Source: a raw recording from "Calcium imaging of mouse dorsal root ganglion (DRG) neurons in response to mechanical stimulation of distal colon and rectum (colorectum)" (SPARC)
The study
The authors image dorsal root ganglia (DRG, T12 to S1) kept ex vivo and still connected to the colorectum, to characterise how colorectal sensory neurons respond to mechanical stimuli (distension, mucosal shear) and to chemical stimuli, and where those neurons lie.

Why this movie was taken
It is one of many recordings, each capturing a whole ganglion during one stimulus. Here it is the T13 DRG of a male mouse, 9.4 weeks, saline group. The stimulus, read from the file name, is fluid flow along the colorectal lining (mucosal shear; 20-30 ml/min in the record); onset times are not recorded. VGLUT2 neurons express GCaMP6f (brighter when calcium rises); only a small share of a ganglion's neurons serve the colon. Top: widefield fluorescence, reduced in size. Bottom: same field, aligned, showing local rise over baseline relative to surroundings (black none, white 4%), lightly smoothed; it hides field-wide changes, and focus shifts, movement or debris can light it up. Rings or crescents during shifts are probably dust. 175 frames, 0 to 34.8 s, one in 20 of 3500 kept, so brief events can be missed. Scale not recorded.

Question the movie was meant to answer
Do any neurons in this ganglion change their calcium signal during the recording with mucosal shear, and if so which and when?

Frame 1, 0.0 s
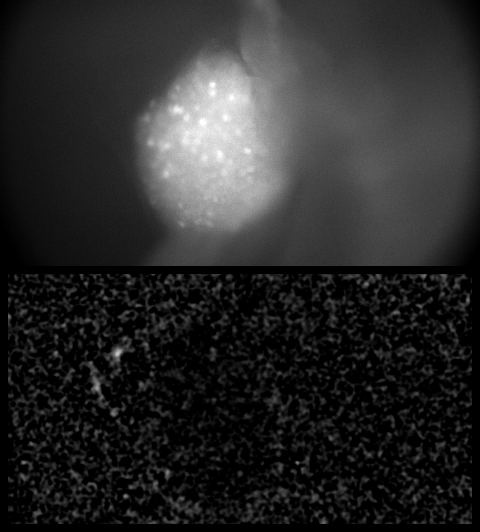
This T13 dorsal root ganglion houses the cell bodies of sensory neurons, each with one axon branch running to peripheral tissue and another to the spinal cord. Glutamatergic, VGLUT2-expressing neurons carry GCaMP6f. In colonic afferents, flow dragging on the mucosa can open mechanically gated channels at the endings, directly or through signals from the epithelium. If spikes follow and invade the soma, voltage-gated calcium channels open and GCaMP6f brightens within a fraction of a second, then fades more slowly. The recording asks whether shear recruits any of these cells. Few are expected, because most T13 neurons serve skin, muscle or other organs.

At this moment the ganglion shows no convincing neuronal response. Dozens of round somata stand out from a diffuse glow of deeper, out-of-focus neurons and axons, but that brightness mixes reporter expression, depth and resting calcium, so a bright cell is not necessarily firing. In the map of local rise, the ganglion itself holds only scattered noise. The brightest patch and an oblique streak lie just outside its margin, where there are no visible somata, so they are more likely drifting material or edge movement than calcium. Whether flow has started is unknown; this frame serves as a quiet reference.

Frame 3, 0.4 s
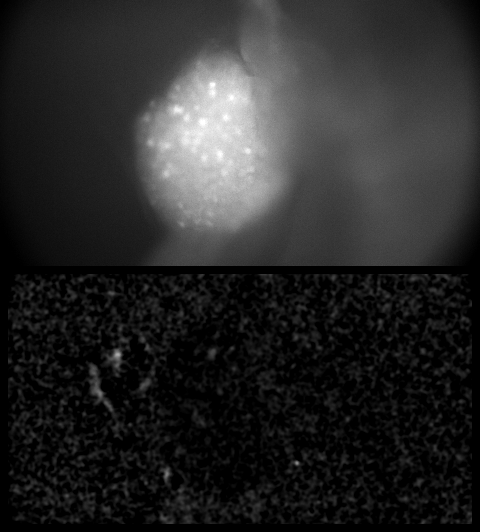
The ganglion still gives no clear neuronal response, but one weak candidate now deserves following. A small, soma-sized patch of local rise sits over the closely paired bright somata toward the narrower end of the ganglion; it was barely separable from noise at the start and is now somewhat clearer. A modest calcium rise in one of these neurons would look like this, but so would a slight focus or position change, because bright, sharp-edged cells produce false rises most easily. The rise is far weaker than a typical spike burst, and it emerges partly because the background noise has fallen.

The patch and streak outside the ganglion persist, now joined by a faint arc at the nearby margin. Their shapes and positions fit dust or edge movement better than somata, as do the small spots along the ganglion's border. Other neurons look steady, so no recruitment by shear can be claimed yet.

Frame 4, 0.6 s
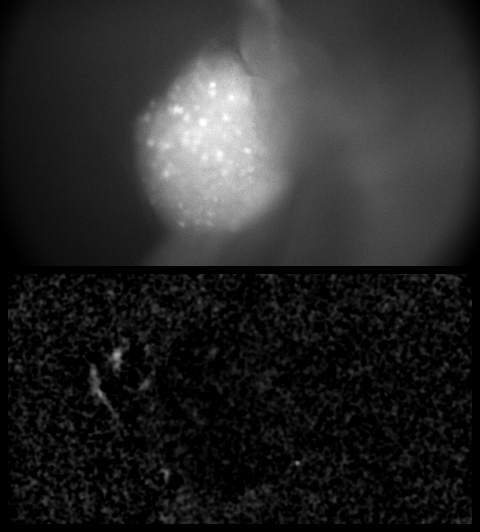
The ganglion is still quiet, and the one candidate from the previous note shows nothing like a transient. Over the paired bright somata near the narrower end, the local rise has slipped by only about a fifth in 0.2 s, and the two cells look unchanged in the raw fluorescence. A change this slight is no larger than frame-to-frame flicker. A calcium pulse from a spike or two should rise quickly and then fade over several tenths of a second, and sustained firing should build the signal further; this site does neither. A small, steady offset in two bright, sharp-edged cells is what a slight change of position or focus would give, so I would no longer treat this as a response.

The patch and streak outside the ganglion, and the arc at its margin, keep nearly the same place and strength. That steadiness suggests a small fixed offset from baseline, probably from dust or the tissue edge, rather than calcium rising and falling in neurons. No shear-evoked recruitment is evident yet, and flow may not have begun.

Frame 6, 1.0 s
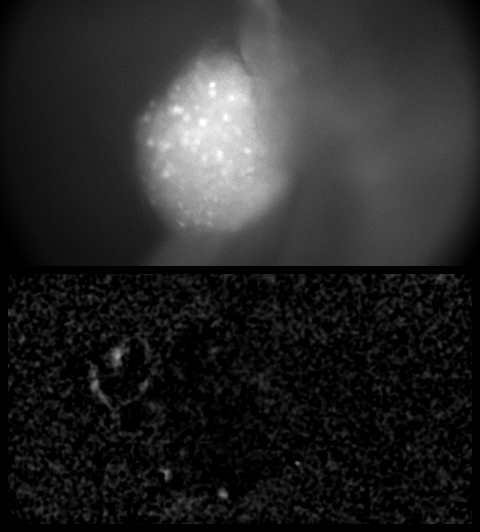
One neuron at the broad end of the ganglion may be starting to take up calcium, making it the best candidate so far. A compact, soma-sized spot of local rise, absent at 0.6 s, appears at 0.8 s and is clearer at 1.0 s, at the ganglion's edge beside the cluster of small somata. Calcium entering with a spike or a few spikes, faster than it is cleared, would raise GCaMP6f fluorescence this abruptly. The rise is only 2-3%, too small to see by eye in the raw fluorescence, and no resting soma stands out there, so the cell is probably dim or below focus.

Slight movement of this edge is the main alternative, because the arc at the opposite margin has extended toward a ring. Against it, the neighbouring small somata hardly shift over this half second, and none of them brightens with the spot. A fast rise followed by a slower fade would favour calcium. The paired somata at the narrower end stay at their weak, steady level. Even if real, this activity could be spontaneous, since flow onset is unknown.

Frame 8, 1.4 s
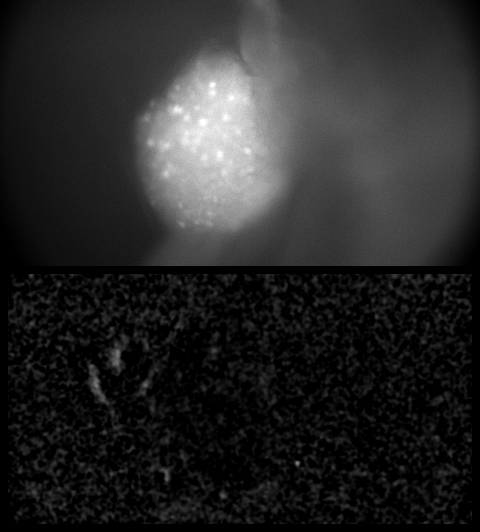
The neuron at the broad end has probably fired a spike or a few and is now clearing the calcium. Its soma-sized spot jumped up within about 0.4 s, peaked at 1.0 s and has faded smoothly to less than half by 1.4 s. A fast rise and slower decay, over roughly 0.6 s, is the shape expected when voltage-gated channels open briefly and pumps and buffers then remove the calcium. A neuron firing steadily should have held or built its signal.

Movement explains this less well. The ring near the opposite margin broke into two separate streaks over the same interval, so dust or the far edge did shift a little, but the ganglion itself hardly moved, and the small somata beside the spot, whose sharp edges would show displacement most readily, did not brighten and fade with it. The rise was only 2-3%, too little to see by eye in the raw fluorescence. The pinpoint spot at the far margin persists but is smaller than a soma, so it is probably debris. The other neurons remain steady. One brief transient in one cell could be spontaneous, so no shear recruitment is evident; a repeat of the same shape at the same site would strengthen the calcium reading.

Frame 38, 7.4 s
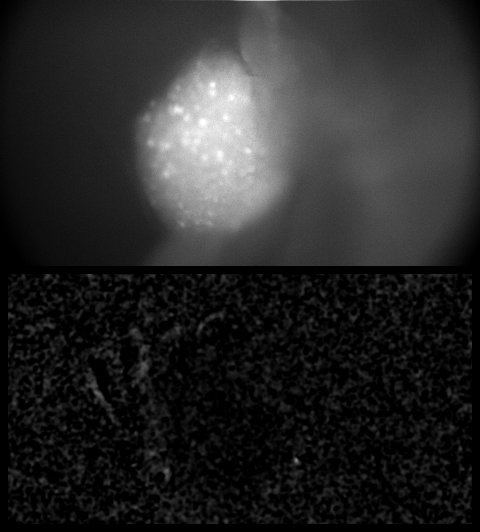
The neuron at the broad-end edge fires again while the ganglion begins to be tugged rhythmically. Its spot, gone by about 3 s, returns abruptly at 5.8 s, peaks at 6.0 s at a raw rise of 2-3% and decays to little by 7.0 s. This repeats the earlier event in place, size and shape, so a spike or a few spikes loading the soma with calcium is now the better reading for both.

The tug is a separate process. The patch outside the opposite margin brightens in an isolated pulse near 2.4 s, then at about 4.6, 5.8 and 7.0 s, and has largely collapsed by 7.4 s. It is broader than a soma, lies where no somata are visible and swings with a small to-and-fro shift of the whole ganglion, so it reports moving tissue or dust. The paired somata near the narrower end rise and fall with the same rhythm, in the opposite phase, as sharp-edged cells do when displaced; I read them as movement.

The broad-end neuron does not follow every tug: it stays dark at 4.6 s and only fades through the one at 7.0 s, although the shift at 7.0 s is as large as at 5.8 s. That argues against displacement. The pull could come from the bath, from flow or from gut contraction through the attached nerve; this is a guess and does not mark stimulus onset. Sustained shear-evoked firing is still not evident.

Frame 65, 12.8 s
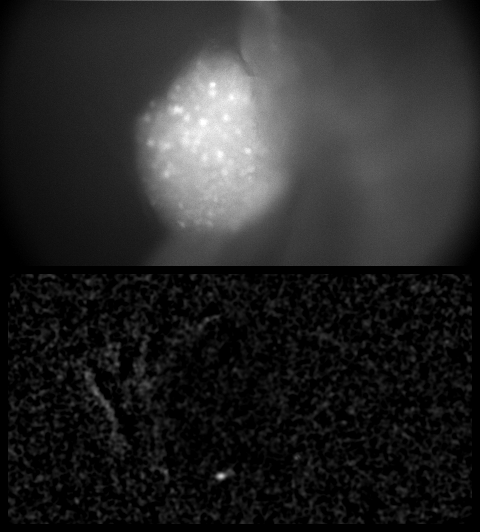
One neuron near the broad end of the ganglion now fires the first strong, prolonged response of the recording. Its soma begins to brighten at 8.0 s, reaches a first peak near 9.0 s, dips at 9.6 s, then climbs again and holds the map's 4% ceiling from about 10.2 to 11.6 s before falling to roughly 60% of it by 12.8 s. In the raw fluorescence the cell gains about a tenth over its surroundings at its peak near 11 s, so a soma that was inconspicuous at rest briefly stands out as a bright cell. Two bouts of spikes probably opened voltage-gated calcium channels, the second before the first load was cleared. The fall, lasting seconds, is much slower than after a brief transient, so firing tapered off or a large calcium load took longer to pump out.

The patch and arc on the opposite side keep pulsing, near 8.2, 9.6, 11.0 and 12.4 s, but this soma does not pulse with them; it rises through two tugs and stays up through the next. That argues against movement. The separate neuron at the ganglion's edge gives another small, brief transient at 9.2 to about 10.2 s, again fast up and slower down, so at least two cells here are active. Without a known flow onset, shear-evoked and spontaneous firing can't be separated.

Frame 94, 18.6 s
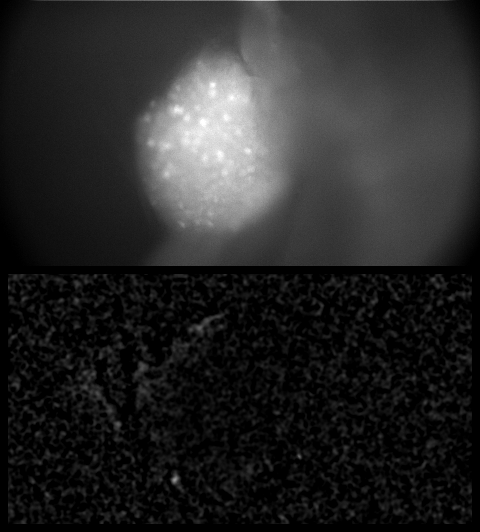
The neuron that fired strongly has cleared most of its calcium, and the edge neuron gives another brief transient. The strong cell's signal falls with a time constant of about 2.5 s: weak by 14 s and barely above noise by 17 s, as expected once firing ends and pumps and exchangers catch up. The edge neuron jumps up at 15.2 s, peaks at 15.6 s and is nearly gone by 16.2 s, at the same place and size as before, so it probably fired a spike or a few again. A dim spot beside the strong cell comes and goes around 17.4 to 18.0 s; it could be a neighbour's small transient but is too weak to count.

A different signal starts at 15.6 s near the small somata, at the ganglion's edge. It peaks near 15.8, 17.4 and 18.8 s, each time as the opposite-side patch collapses, and falls to almost nothing when the patch is bright. A weaker companion pulses in step with it, while a patch between the two does the reverse. Three sites locked to the tug, one with opposite sign, fit a shadow or fold sliding over the tissue, not one cell's calcium. The tug itself continues about every 1.4 to 1.6 s. Two active cells are not population-wide recruitment, and no sustained response to shear is evident.

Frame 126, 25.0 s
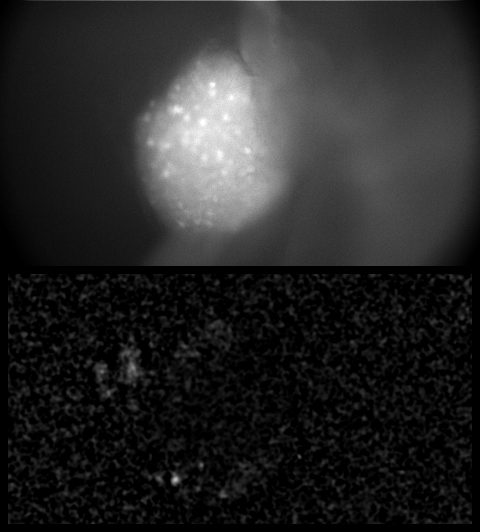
The edge neuron at the broad end is active again, while the neuron that fired strongly around 11 s stays quiet. The edge cell is dark from about 17 to 23 s, then jumps up at 23.4 s, fades over about a second, and has begun a second small rise at 25.0 s. Each event is like its earlier ones, a quick rise and slower decay expected from a spike or a few spikes, so this cell seems to fire sparsely and irregularly. It passes through the tugs near 19.8 and 21.4 s with no response, so displacement alone does not light it up.

The brightest spot inside the ganglion is still the one near the small somata, and I read it as movement. It swells near 20.6, 22.2 and 24.2 s, dips whenever the opposite-side patch is bright, and carries its weaker companion with it; at 23.2 to 23.4 s it opens into an arch around a dark centre, as an edge sliding past would do. Its gradual strengthening fits that edge settling in a new position and needs no sustained calcium rise. The tug is slowing, with the last interval over 2 s. If flow is running, it has not visibly recruited many neurons.

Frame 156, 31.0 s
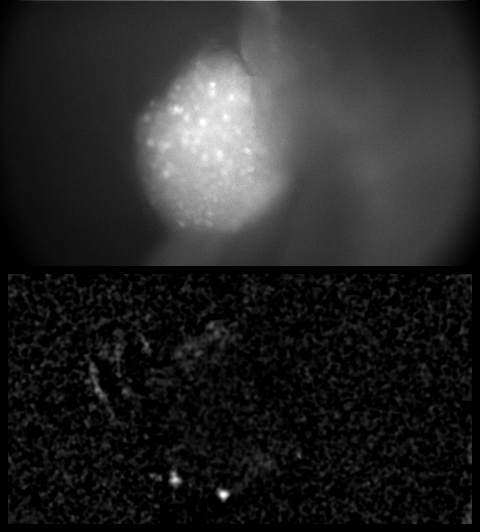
The edge neuron at the broad end has moved from sparse single transients to sustained firing. The transient beginning at 25.0 s peaks at 25.2 s and is gone by about 27.5 s. After a quiet second the cell climbs from baseline at 28.6 s in steps, passing its earlier peaks within about half a second and reaching the map's ceiling region by 30.0 s, where it stays, with small dips, through 31.0 s. The raw rise is 5 to 7%, two to three times that of its earlier events. Stacked steps mean new calcium entry before the last load is cleared, so the cell is probably spiking repeatedly; no comparable rise appears in the somata around it.

The rhythmic tug made a last, broad pulse near 25.8 s and stopped by about 26.6 s, so this activity is not driven by tissue swinging. The spot near the small somata dipped with that last pulse, then became almost steady, with its companion, once the swinging ended. A tug-locked spot that freezes when the motion stops fits displacement, so I do not count it as a second firing neuron. Slow drift continues, with a diffuse rise at the narrower end. A slowly adapting or delayed response to flow would fit the edge cell, but so would spontaneous firing. Most neurons remain unrecruited.

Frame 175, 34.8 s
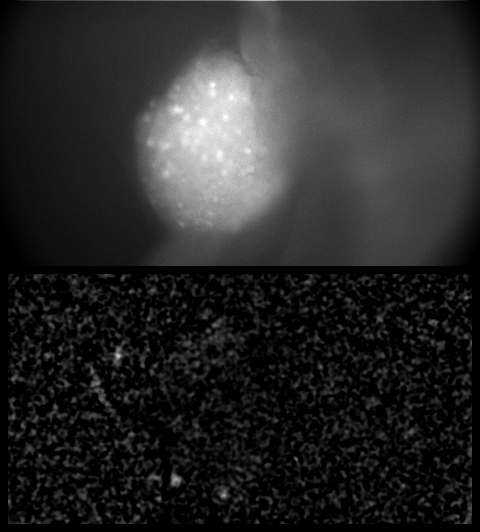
The edge neuron at the broad end keeps firing in bouts and is clearing calcium as the recording ends. From its level at 31.0 s the signal falls by about 40% to 31.6 s, climbs to its highest level, at the map's ceiling, around 32.4 to 33.0 s, dips at 33.4 to 33.6 s, rises again by 33.8 to 34.0 s, then declines through 34.8 s. The raw rise reaches 7 to 9% at the highest peak. Each rebound fits a fresh group of spikes admitting calcium before pumps have removed the last load, with bouts roughly 1.5 s or more apart. The final frame is noisier, so the size of the last drop and the faint ring around the cell are both uncertain.

The spot near the small somata holds nearly steady, with its weaker companion, and shows none of these rises and falls. It pulsed only while the tissue was swinging, so I read it as a displaced edge or shadow. The compact spot beyond the opposite margin lies outside the ganglion and is the same shifting material.

Overall, two neurons showed convincing calcium changes: one fired strongly from 8 s, peaking near 11 s, and the edge cell gave brief transients from 0.8 s onward and sustained bouts from 28.6 s. Without a flow onset, neither can be assigned to shear.

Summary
The T13 ganglion houses sensory cell bodies, a small share of which serve the colorectum. Mucosal shear can open mechanically gated channels at colonic endings; if spikes invade the soma, calcium enters and GCaMP6f brightens. Two neurons at the broad end changed convincingly; the other somata stayed steady. One fired strongly: it rose from 8.0 s, dipped at 9.6 s, peaked near 11 s at about a tenth above its surroundings, and faded over several seconds, to near baseline by 17 s. The second, at the ganglion's edge, gave brief transients of 2-3%, starting near 0.8, 5.8, 9.2, 15.2, 23.4 and 25.0 s, each fast to rise and slower to fall. From 28.6 s it fired in sustained bouts of up to 7-9% to the end. A rhythmic tug also swung the whole ganglion: an isolated pulse near 2.4 s, then repeated pulses from about 4.6 to 26.5 s. It explains the flares outside the margin, the paired somata at the narrower end, and the spot near the small somata that pulsed from 15.6 s and froze when the tug stopped. Those are movement, not firing.

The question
Yes for calcium changes, no for their cause. Two neurons changed: the strong cell from 8 to about 17 s, and the edge cell repeatedly, most of all from 28.6 s. Both sites also fired in a second recording of this same field, probably during distension, when the ganglion barely moved; there the strong cell rose from about 9.4 s and the edge cell gave a series of transients. The small-soma spot was silent there. That supports two real neurons, but it shows their activity is not specific to shear. The edge cell was active by 0.8 s and could be spontaneous. With no flow onset, neither can be assigned to shear. Widespread recruitment did not occur, although dim, deep or very brief responses could be missed.

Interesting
1. Both neurons were active in recordings labelled shear and probably distension. In mice, afferents answering both stretch and mucosal stroking are described only in the pelvic pathway, whereas T10-L1 ganglia serve the splanchnic one (PMC6288476). Flow may therefore have distended the gut, or these cells fire spontaneously or serve another organ. Confidence is high that they fired, low on why. Record luminal pressure, repeat trials with logged onsets and no-flow controls, and back-label colonic neurons.

2. The edge cell's small transients may be single spikes: in the lumbosacral version of this preparation, GCaMP6f resolved individual spikes up to about 4 Hz (PMC6513768). The five seen during the tugging began within 0.4 s of a tug, but about ten other tugs evoked none, and chance could give that timing. Its sustained firing began about 2 s after the tug stopped, so an off-response or delayed epithelial signalling is possible but unproven. Use all 3500 frames to time spikes against each tug, over repeated trials.

3. The tug slows, from intervals of about 1.2 s to more than 2 s, then stops. Another shear recording of this ganglion showed no comparable swing, so it is not a routine result of flow. A faltering pump or gut contraction could cause it, although this group's published bath already contains nifedipine to quiet gut muscle (PMC6513768). I am confident of the rhythm, unsure of its source; sampling every 0.2 s could also disguise a faster one. Film the gut and log the pump.

